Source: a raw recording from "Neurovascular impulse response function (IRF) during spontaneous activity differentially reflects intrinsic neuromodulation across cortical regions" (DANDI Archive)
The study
The authors use widefield imaging of the dorsal cortex of awake, head-fixed mice to ask whether the coupling between spontaneous neuronal activity and haemodynamics depends on neuromodulation.

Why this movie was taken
It is one of many resting-state recordings, with no stimulus, and was not chosen for what it shows. The female Thy1-jRGECO1a mouse has EEG electrodes and windows over both hemispheres; anterior is up, but the picture may be mirrored or rotated. Left: population neuronal calcium (jRGECO1a). Middle: norepinephrine (GRAB-NE). Right: total haemoglobin (blood volume, from reflectance; dilating vessels brighten). All panels show the same field as change from each pixel's clip median; brighter is more. Ranges, black to white: calcium -7.1 to +8.2% dF/F, GRAB -3.0 to +3.2% dF/F, haemoglobin -2.0 to +2.0 uM. 181 frames, 0.3 s apart, 0-54 s, cut from a 10 Hz recording of 6000 frames; in the middle and right panels every other frame is interpolated. Single cells are not resolved. Fluorescence was corrected for haemoglobin absorption, but vessel artefacts can remain; motion and bleaching were not corrected. No spatial scale. Pupil (recording median 26% of eye diameter) was widest at 4-10 s (30-35%) and 28-36 s (30-31%); body movement was highest at 30-34 s and 42-44 s.

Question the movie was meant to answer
How do spontaneous calcium, norepinephrine and blood volume vary over the cortex and relate to each other and to arousal?

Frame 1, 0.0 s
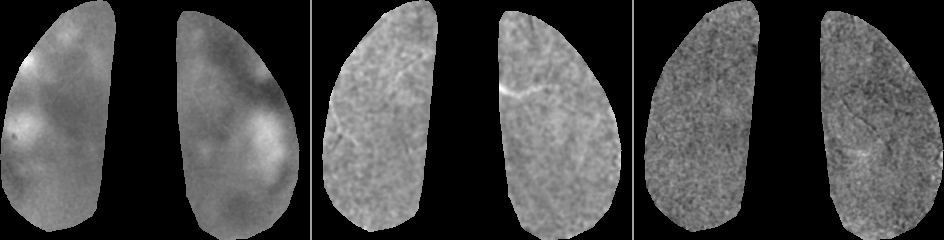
The excitatory neurons of the dorsal cortex are active in local, roughly mirror-symmetric patches, while norepinephrine is fairly even and blood volume is low. Thy1-driven jRGECO1a reports mainly pyramidal-cell calcium, pooled over many cells and their processes. GRAB-NE reports extracellular norepinephrine, which comes from locus coeruleus axons that spread widely through cortex, so its changes are expected to be broad and to follow arousal. Total haemoglobin reports blood volume, set largely by arteriole tone. In other work, local activity dilates arterioles about a second or more later, whereas norepinephrine tends to constrict them; the recording asks how these two influences combine without a stimulus.

Here calcium is raised in lateral cortex of both hemispheres, probably somatosensory areas, with another focus farther forward at the lateral edge on one side. Such pairing fits callosal or shared thalamic drive. GRAB-NE sits slightly above its median almost everywhere, though uncorrected bleaching could contribute; its thin branching lines follow vessels and are probably residual blood or motion artefact, not local release. Haemoglobin is slightly below median across both hemispheres, with no swelling matching the calcium patches, perhaps because the vascular response lags. The pupil has not yet reached its first wide period.

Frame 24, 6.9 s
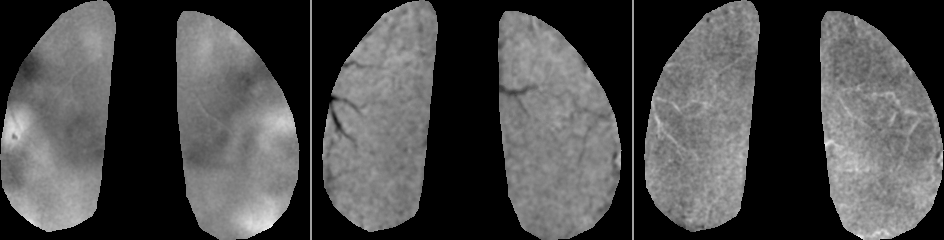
Excitatory neurons surge across both hemispheres as the pupil starts to widen. Calcium is raised almost everywhere from 4.8 to 6.0 s, averaging nearly +5% at 5.1 s and peaking again at 6.0 s, and is strongest in central-medial cortex at 7–8%. Shared thalamic input or arousal-linked drive could recruit so much cortex together. By 6.9 s the surge is over and activity is confined to lateral and posterior patches.

Blood volume follows regionally. Tissue and pial branches behind frontal cortex swell at 6.0–6.9 s, in a pattern resembling the calcium surge about a second earlier, while frontal cortex stays lower. Arterioles there are probably dilating in response to local activity, although spontaneous vasomotion could add to it.

An earlier event is harder to read. In a single sample at 2.4 s, calcium and GRAB-NE rise broadly while haemoglobin drops by about 1 uM, and blood volume is back above median by 3.0 s. That is too brief to assign confidently to arteriole constriction, and the GRAB-NE rise is strongest along frontal vessels, so movement or another shared optical change probably contributes heavily. GRAB-NE is modestly raised during the later surge and near median by 6.9 s, so norepinephrine need not peak with calcium.

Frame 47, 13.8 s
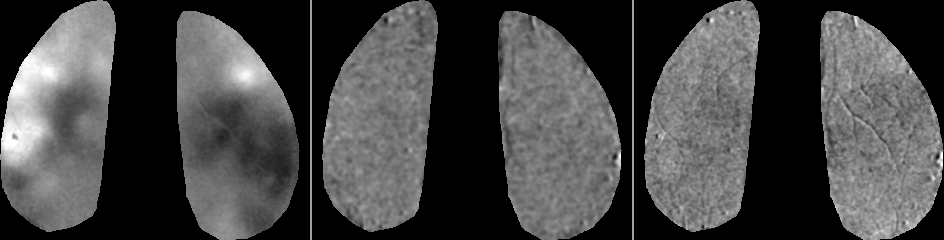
Norepinephrine probably pulses through the cortex while the pupil is widest, and excitatory activity later becomes strikingly lopsided. GRAB-NE climbs from 7.2 s to almost +2% in both hemispheres at 7.8 s, most in paired central-medial tissue while vessels stay dark, and is back near median by 8.4 s. It follows the calcium surge by about two to three seconds. A sensor unable to bind norepinephrine, in another mouse, varied within about ±1%, so real release is likely; that sensor also showed ring-like medial patches, so the shape alone proves nothing. Blood volume dips at 7.8 s, compatible with brief constriction, and calcium is broadly lowest at 8.1 s.

Next, neurons fire together in anterolateral and frontal cortex of both sides at 9.9 s. Blood volume rises over the same regions from 10.8 s and is highest frontally at 11.4 s, as activity-driven dilation would produce. GRAB-NE is lowest there then; waning norepinephrine could permit the dilation, but leftover haemoglobin absorption would give the same match.

Both lateral cortices burst at 12.3 s. From 13.2 to 13.8 s one remains strongly active while its counterpart is suppressed, except for a paired anterior focus at 13.8 s, so callosal or thalamic coupling is not constant. Paired bright-dark vessel edges at 13.8 s suggest brain movement.

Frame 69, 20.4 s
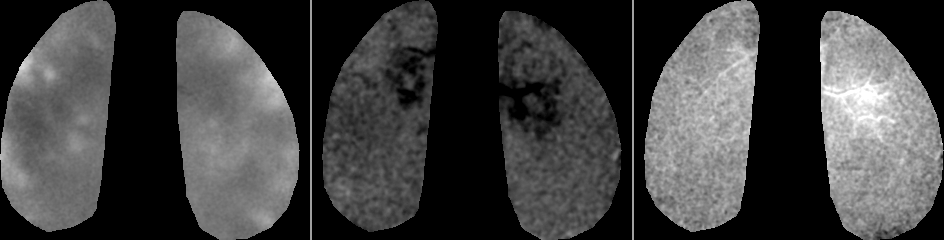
Arterioles near the midline are probably dilating. Blood volume was low across both hemispheres at 19.2 s, is up by more than 1 uM at 19.8 s and holds there at 20.4 s, most along a pial branch and the surrounding central-medial tissue of one hemisphere, with a weaker counterpart opposite. Calcium was raised near the stronger site at 19.2 s, so neurovascular coupling is plausible, though the rise is fast and global enough that vasomotion must contribute. Both lateral cortices had fired strongly at 18.9 s, yet only one of them now exceeds the cortical average in blood volume, so calcium amplitude alone does not predict the response.

GRAB-NE in tissue is still close to median at 19.8 s and falls broadly to about -1.4% at 20.4 s, deepest around these branches, while blood volume is unchanged. Waning norepinephrine could therefore sustain the dilation but hardly start it. Residual absorption may shape the vessel-weighted part, but the lag is not that of a simple simultaneous mirror.

Excitatory activity keeps reorganising. Anterolateral cortex is active on both sides at 16.8 s beside suppressed lateral patches; at 18.3 s one hemisphere's anterolateral cortex is deeply silent while the opposite lateral cortex is active. Both lateral cortices burst at 18.9 s, and one alone continues at 19.2 s.

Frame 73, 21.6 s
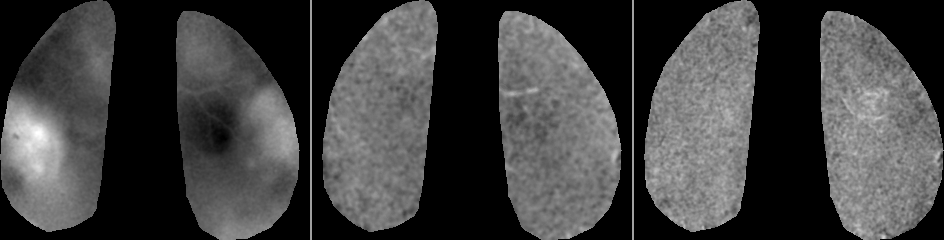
The central-medial vascular swelling subsides within about a second, while excitatory neurons shift from small paired foci to one large lateral burst. Blood volume falls first along the branch leaving the midline. The finer branches farther out keep a faint excess at 21.6 s, so arterioles are probably regaining tone, with downstream blood clearing last.

GRAB-NE returns from its broad low to near median, and the midline branch flips from dark to slightly bright, as residual absorption or movement would produce. A low central-medial GRAB-NE patch remains mainly in the hemisphere that still holds a haemoglobin excess and has gone opposite, where the excess has also gone. That match favours leftover blood absorption over local norepinephrine as the reason it persists.

Calcium forms mirror-image anterolateral foci at 21.0 s; by 21.6 s, lateral cortex surges strongly on one side and more weakly on the other, while frontal and central-medial tissue falls silent. The 0.3 s onset suggests synchronous recruitment. The central-medial calcium drop cannot simply be blood absorption, since blood volume there is falling. No clear swelling has yet followed the burst.

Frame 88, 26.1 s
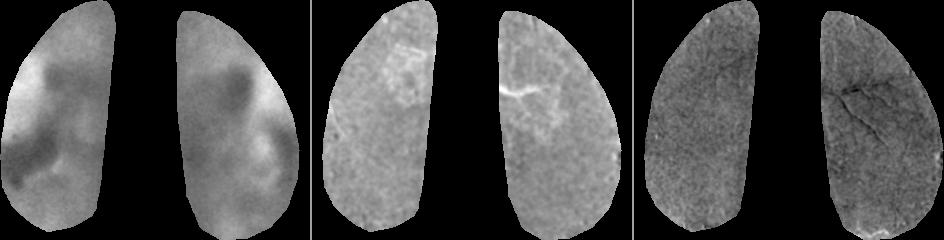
The lateral burst ends within about 0.6 s, and excitatory activity later reorganises into a nearly mirror-symmetric pattern of active and suppressed zones. Compact foci come and go meanwhile: a small central one at 22.8 s, lateral ones at 23.4–23.7 s, and a brighter central one in one hemisphere at 24.6 s. By 26.1 s anterolateral cortex is active on both sides, beside suppressed lateral patches. Shared callosal or thalamic input, with local inhibition or down-states next to it, could produce this.

Blood volume rises across both hemispheres to about +0.6 uM at 23.4 s, nearly two seconds after the burst, then falls below median by 24.0 s and to its lowest, about -0.6 uM, at 25.8 s, with dark midline branches. The burst site holds only about 0.15 uM more than the rest of cortex at 22.2–22.8 s. Any activity-driven dilation is therefore weak and nearly lost in the whole-cortex swing.

GRAB-NE is low from 22.2 to 23.4 s, rises at 24.0–24.6 s, dips, then rises again by 25.8 s as blood volume falls. The opposition fits norepinephrine-driven constriction, but the swings are quick and vessel-weighted. At 24.0 s the same branches brighten in both signals, so simple uncorrected absorption is not enough; overcorrection or movement could contribute.

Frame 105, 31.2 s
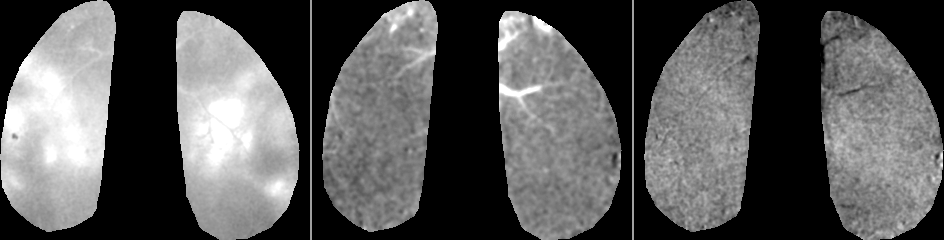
Excitatory neurons go from patchy, partly suppressed activity to a widespread bilateral surge as body movement reaches its highest level, with the pupil already wide. The anterolateral activity of 26.1 s gives way to deep, roughly paired suppression at 27.0 s, plausibly a down-state. A modest broad rise comes at 28.2 s; small foci reappear at 30.3 s, spread by 30.9 s, and at 31.2 s calcium averages about +5% on both sides, 7–8% centrally. Movement-related sensorimotor and arousal input probably drives this, though vessel outlines in calcium show that brain motion or residual absorption contributes.

GRAB-NE rises across both hemispheres to about +1.7% at 29.4 s, before the surge and about a second after the smaller calcium rise, then returns to near median by 31.2 s, staying bright along frontal vessels. Blood volume is lowest frontally and along midline branches at 29.4 s, fitting norepinephrine-driven constriction or residual absorption. GRAB-NE also rises posteriorly, where blood volume barely drops, favouring some real release.

Haemoglobin is above median in most tissue by 30.6 s, except frontally, before the surge, so the surge cannot have caused that recovery; the 28.2 s activity is too distant to be a confident cause.

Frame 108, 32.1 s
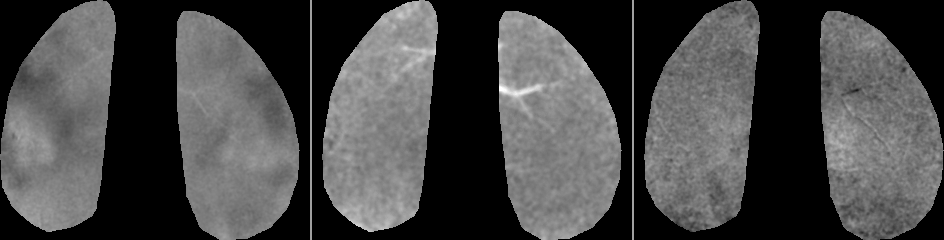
The widespread excitatory surge collapses within about 0.6–0.9 s while the animal is still in its high-movement period, so the surge is a transient, not sustained drive locked to movement. Calcium fades first in medial cortex and lingers in lateral patches. By 32.1 s anterolateral cortex is slightly below median on both sides, with modest activity behind it. Shared inhibition after the burst, or a change in sensorimotor input, could explain this, although reduced brain motion may add to the drop.

Blood volume at 31.8 s is near its overall median, but stays raised in central-medial cortex, mainly in one hemisphere, while frontal and posterior tissue is lower; an oblique pial vessel stands out. This pattern overlaps the strongest surge sites more closely than it did at the surge itself, so early activity-driven dilation is likely, even though some of that tissue was already raised at 31.2 s.

GRAB-NE is slightly below median at 31.8 s. Neither it nor haemoglobin was sampled at 32.1 s, so the apparent GRAB-NE rise and blood volume fall then cannot be timed or assigned to norepinephrine-driven constriction.

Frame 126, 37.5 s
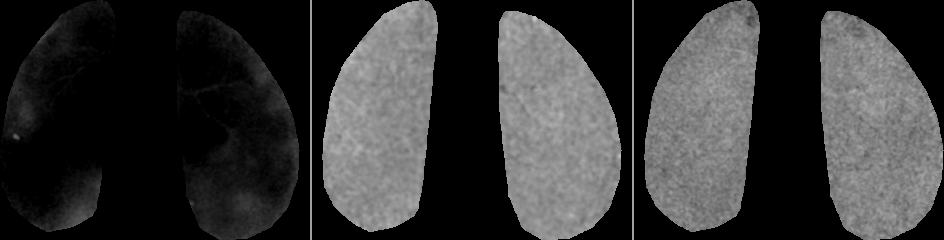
The calcium signal collapses across nearly all cortex at 37.5 s, deepest medially and centrally, after being near median at 37.2 s. Pyramidal neurons may have entered a shared down-state, and vessels and some posterior tissue fall less, which a uniform dimming would not produce. However, local silencing this deep occurs elsewhere without ever spreading over the whole cortex, so a failed or disturbed fluorescence frame is the more likely reading. GRAB-NE and haemoglobin were not sampled at that moment and cannot test it.

Before this, the movement surge is followed by deep paired suppression of central-medial cortex at 32.4 s. GRAB-NE is broadly raised by 32.4 s and reaches about +1.3% at 33.0 s, roughly two seconds after the surge, then falls below median by 34.2 s. Midline pial branches swell at 33.0 s and blood volume is up everywhere at 33.6 s, about 2.4 s after the surge, fitting delayed dilation. By 34.8 s blood volume is low everywhere and GRAB-NE high again, compatible with constriction; but vessels flip from dark to bright, so residual haemodynamics are likely.

The lateral cortices alternate: one bursts at 34.5 s and the other at 34.8 s as the first is suppressed. Paired anterolateral foci return at 35.7 s.

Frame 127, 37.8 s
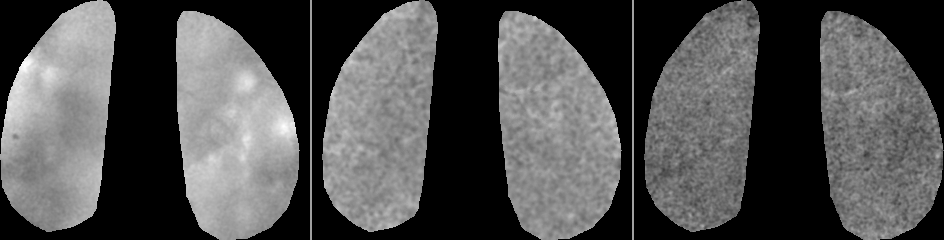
Excitatory activity is back across both hemispheres 0.3 s after the collapse. Calcium is clearly above median in most cortex, averaging about +3%, with paired anterolateral foci and, in one hemisphere, a far-lateral focus and a chain of small central patches; some lateral-posterior tissue stays lower. Pyramidal neurons could be entering a shared up-state through thalamic or callosal drive. The structured foci suggest real activity, but so deep and brief a dip followed by near-complete recovery strengthens the case for a disturbed fluorescence frame at 37.5 s, so the jump from that frame should not be read as a burst; the level reached is itself only a moderate broad rise.

Blood volume has gone from about +0.3 uM at 37.2 s to -0.2 uM, with no sample between, while a midline pial branch stays relatively bright. A change this quick cannot confidently be assigned to arteriole constriction. GRAB-NE is near +0.5% at both times, giving no sign of a norepinephrine pulse driving the recovery or the blood volume drop. Its matching branch turns slightly bright, so movement or overcorrection is likelier there than local release.

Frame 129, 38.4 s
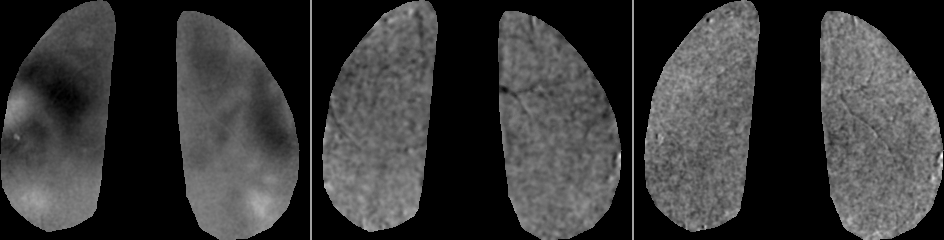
Excitatory neurons that were active a moment ago fall silent while a separate posterior pair becomes active. By 38.1 s the anterolateral foci of one hemisphere have faded and mirror-image posterolateral foci, probably in visual areas, have appeared. By 38.4 s calcium is deeply low from anterolateral to central cortex on that side, and in a lateral band opposite that includes the far-lateral focus of 37.8 s. This fits local down-states after a brief up-state, through inhibition or lost thalamic drive. Unlike the collapse at 37.5 s, the drop develops over two frames and spares neighbouring foci, including a far-lateral one, so a failed frame is unlikely.

Blood volume stays slightly low, about -0.2 uM, while GRAB-NE falls from above to below median in both hemispheres, most along the midline branches. If norepinephrine is waning, arterioles show no relaxation yet, so the two signals are not simply opposed here and simultaneous blood absorption cannot explain the broad GRAB-NE fall; movement or overcorrection could explain its vessel-weighted part. Haemoglobin shows no matching patches, so blood alone does not explain the calcium suppression.

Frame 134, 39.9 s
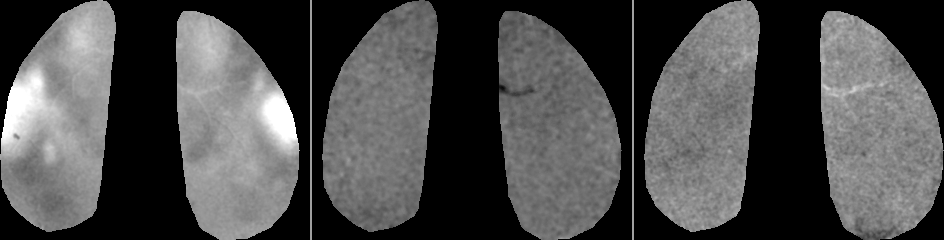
Excitatory neurons in lateral cortex, probably somatosensory areas, fire a strong, near mirror-image burst, switching from partial suppression to intense activity within 0.3 s. The deep suppression of 38.4 s had already given way to paired lateral activity at 38.7 s, so it was brief, as a local down-state would be. That activity fades, and anterolateral cortex on one side is suppressed from 39.3 s until the burst at 39.9 s. Near-simultaneous onset on both sides fits shared thalamic or callosal drive; it falls outside the periods of widest pupil and greatest movement.

Blood volume rises frontally and along midline pial branches by 39.0 s, so this burst cannot have caused it, and lateral cortex has not swelled.

GRAB-NE rises modestly behind these branches at 39.0 s, then falls broadly by 39.9 s, giving no sign of a norepinephrine pulse with the burst. Its main midline branch stays dark even at 39.6 s, when the haemoglobin branch has nearly vanished, so simple concurrent absorption is not a full explanation; movement or interpolation could contribute.

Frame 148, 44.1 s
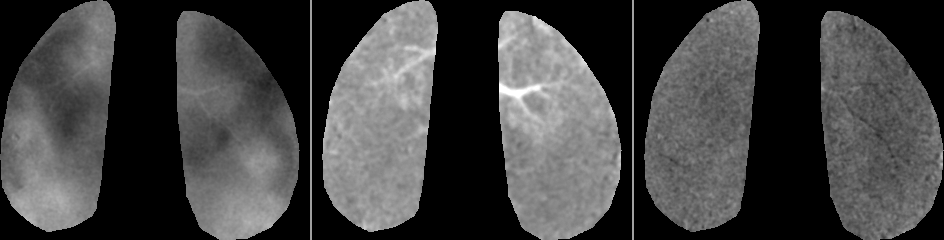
Excitatory neurons in lateral cortex fire a second bilateral burst as the second high-movement period begins, then activity broadens and shifts to posterior cortex. The 39.9 s burst is over by 40.2 s, lateral patches return weakly at times up to 41.4 s, and both sides surge at 42.0 s, one much more than the other, largely fading by 42.6 s. A broad rise of about +3% follows at 43.2 s, strongest centrally. By 44.1 s anterolateral and central zones are suppressed on both sides, while posterior cortex is modestly active. Sensorimotor input may have helped trigger these events, but the similar burst at 39.9 s shows that high movement is not required.

Blood volume loses its midline swelling by 41.4 s and stays near or slightly below median. It shows little sign of the 39.9 s burst and only a weak local excess near the stronger 42.0 s site about a second later. The low shown at 44.1 s is interpolated and not yet established.

GRAB-NE rises across tissue at 40.8–41.4 s, with the midline vessel dark at 41.4 s, favouring some release. It falls at 42.6 s and rises by 43.2 s while blood volume hardly changes, so this swing gives no evidence of constriction. Its branches flip from very dark to very bright without a matching haemoglobin change, so movement or overcorrection probably dominates along vessels.

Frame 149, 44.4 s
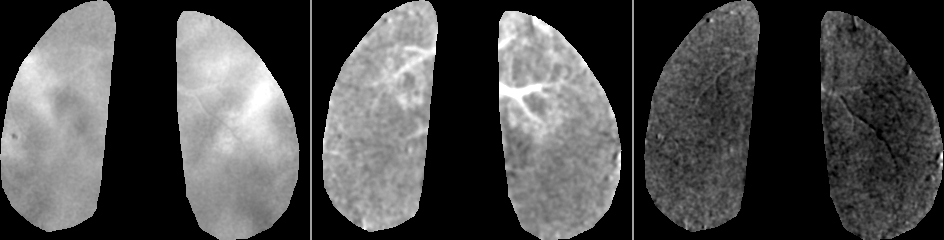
Excitatory neurons in anterolateral cortex switch from suppression to strong activity on both sides within 0.3 s, just as the high-movement period ends. Calcium is most intense in a band running inward from the lateral edge of one hemisphere, with a weaker mirror-image focus opposite, while posterior cortex does not join. Shared thalamic or callosal input could release both sides from a down-state together. Because calcium is lifted over most of the cortex and vessels stand out, brain motion or another shared optical change may add to the broad rise; haemoglobin has no matching patches, so it cannot explain these foci.

Haemoglobin is about 1 uM below median across both hemispheres, and an oblique pial vessel is sharply dark. It was near median at the previous sample, 0.6 s earlier, so the fall appears in one step with the burst. Neither a response to the burst nor a preceding constriction can be inferred; so abrupt and uniform a change is as likely to be optical or movement-related as vascular.

GRAB-NE is raised around frontal and central-medial branches but little posteriorly, where haemoglobin is also very low. That mismatch argues against a simple mirror of blood volume, yet the lacy, vessel-centred pattern suggests movement or overcorrection more than widespread norepinephrine release.

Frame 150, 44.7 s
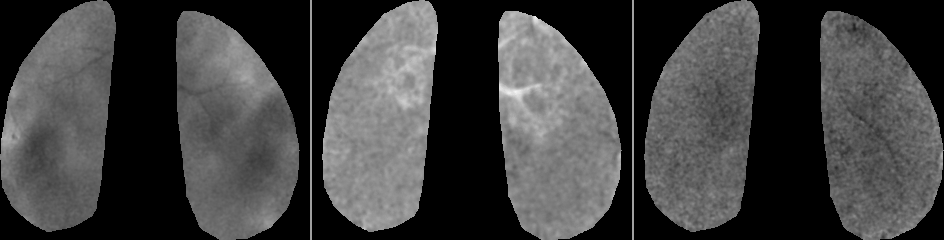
The anterolateral excitatory burst ends within 0.3 s, leaving calcium below median across much of both hemispheres. Pyramidal neurons are quietest in paired lateral to posterolateral patches, while a weak remnant persists along the anterior side of the former active band. Local inhibition or a shared loss of thalamic or callosal drive could produce this down-state. Falls this fast recur after strong local bursts here, so speed alone does not make it an artefact, although single-cell jRGECO1a signals in mouse visual cortex take about 0.4 s to halve after a stimulus (PMC4846379). The midline vessel flips from bright to dark in calcium, so movement or imperfect blood correction probably adds a shared drop. The suppressed patches have no haemoglobin match, which favours a real neuronal component.

Blood volume and GRAB-NE were not sampled at 44.7 s. Their displayed partial recovery toward median is interpolated, so it says nothing about when arterioles regained tone or norepinephrine waned. No local dilation at the burst site can be judged yet.

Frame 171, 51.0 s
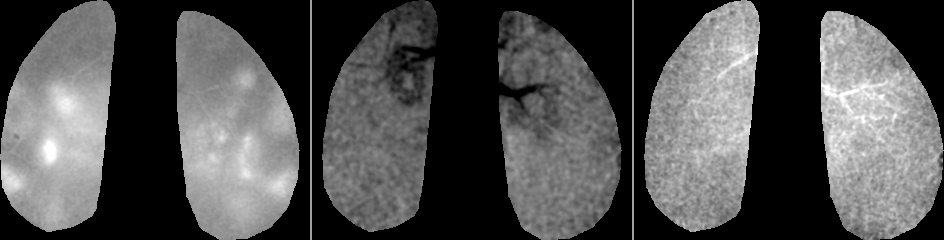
Blood volume swings repeatedly and reaches a broad high, while excitatory activity moves from lateral bursts to compact central and posterior foci. Lateral cortex is deeply suppressed on both sides at 45.3–45.6 s and bursts at 45.9 s, mainly on one side. It bursts again on that side at 47.7–48.0 s and on the opposite side only at 48.6 s, so the hemispheres fire in turn. Anterolateral cortex is silent on both sides by 48.9 s, probably a down-state. Central cortex is active on both sides at 49.5 s, and paired central and posterior foci are strong at 51.0 s. Shared thalamic or callosal drive is plausible for these; the pupil widens slightly after 50 s.

Haemoglobin is low at 46.2 s, raised at 47.4 s, low again at 48.0–48.6 s, above median by 49.8 s and about +0.7 uM at 50.4–51.0 s, with midline branches swollen at 51.0 s. Arterioles are probably dilating. During the second low, the lateral site that fired at 47.7–48.0 s is less depressed than other tissue, fitting weak local dilation beneath the global swing.

GRAB-NE is broadly high at 48.6–49.2 s and falls as blood volume climbs, consistent with waning norepinephrine releasing constriction. Its very dark branches overlie the swollen vessels, so residual absorption probably contributes. The same vessels are faintly bright in calcium, so overcorrection may lift the diffuse signal, but not create the foci.

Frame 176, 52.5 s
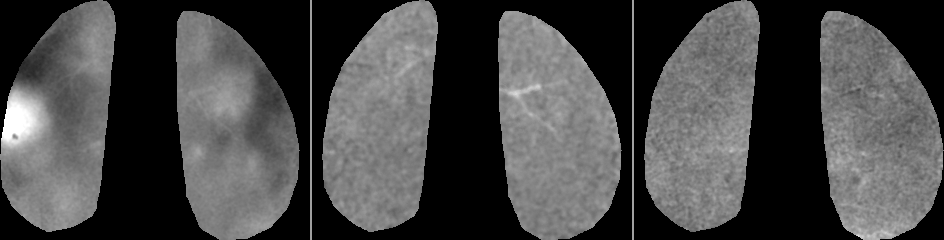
Excitatory neurons in one hemisphere's lateral cortex fire an intense burst within 0.3 s while, at this instant, the opposite lateral cortex is suppressed, as in the lopsided episode at 13.8 s. Beforehand, broad activity averaging nearly +3%, with paired central and posterior foci, lasts until 51.6 s. Activity then moves to an anterolateral focus and weak lateral band by 51.9 s, and calcium is low-contrast at 52.2 s. At 52.5 s the burst abuts silent anterolateral and central tissue, suggesting strong local recruitment, perhaps by thalamic input, with surround inhibition or down-states. A single frame cannot tell whether the other side is excluded or merely late.

Blood volume falls from its high to about +0.2 uM by 51.6 s and is still slightly raised at 52.2 s, with midline branches fading. Arterioles are probably regaining tone after the broad dilation; that fall preceded the burst, so no response to it can yet be judged.

GRAB-NE stays below median through 52.2 s while blood volume falls, so returning norepinephrine did not start this constriction. Neither slow signal was sampled at 52.5 s, so the GRAB-NE climb displayed then cannot be timed.

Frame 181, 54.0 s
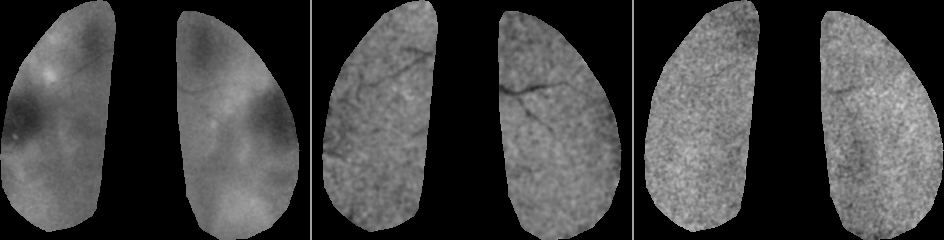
Excitatory neurons in the opposite lateral cortex join within 0.3 s while the first burst is fading, and both sides then fall into a paired down-state. Callosal conduction is expected to be much faster than this lag, so it probably reflects slow spread or staggered release from suppression. At 53.1 s the first site is silent while the second is still active, with weaker anterolateral activity on both sides; both burst sites are suppressed at 53.4 s and again clearly at 54.0 s, beside an anterolateral focus on one side.

Blood volume is about -0.3 uM at 52.8–53.4 s, then rises above median in most tissue by 54.0 s. Most of that change is shared by the whole cortex, but the second burst site goes from well below the cortical average at 52.8 s to above it by 53.4–54.0 s, so local activity-driven dilation probably adds to it.

GRAB-NE brightens broadly to about +1.5% at 53.4 s, most in central-medial tissue and about two seconds after the broad calcium activity of 51.0–51.6 s, then falls as blood volume recovers. Waning norepinephrine could release constriction, though residual absorption would oppose it similarly. The midline branch ends dark in all three signals, so simple absorption is insufficient there; movement probably contributes.

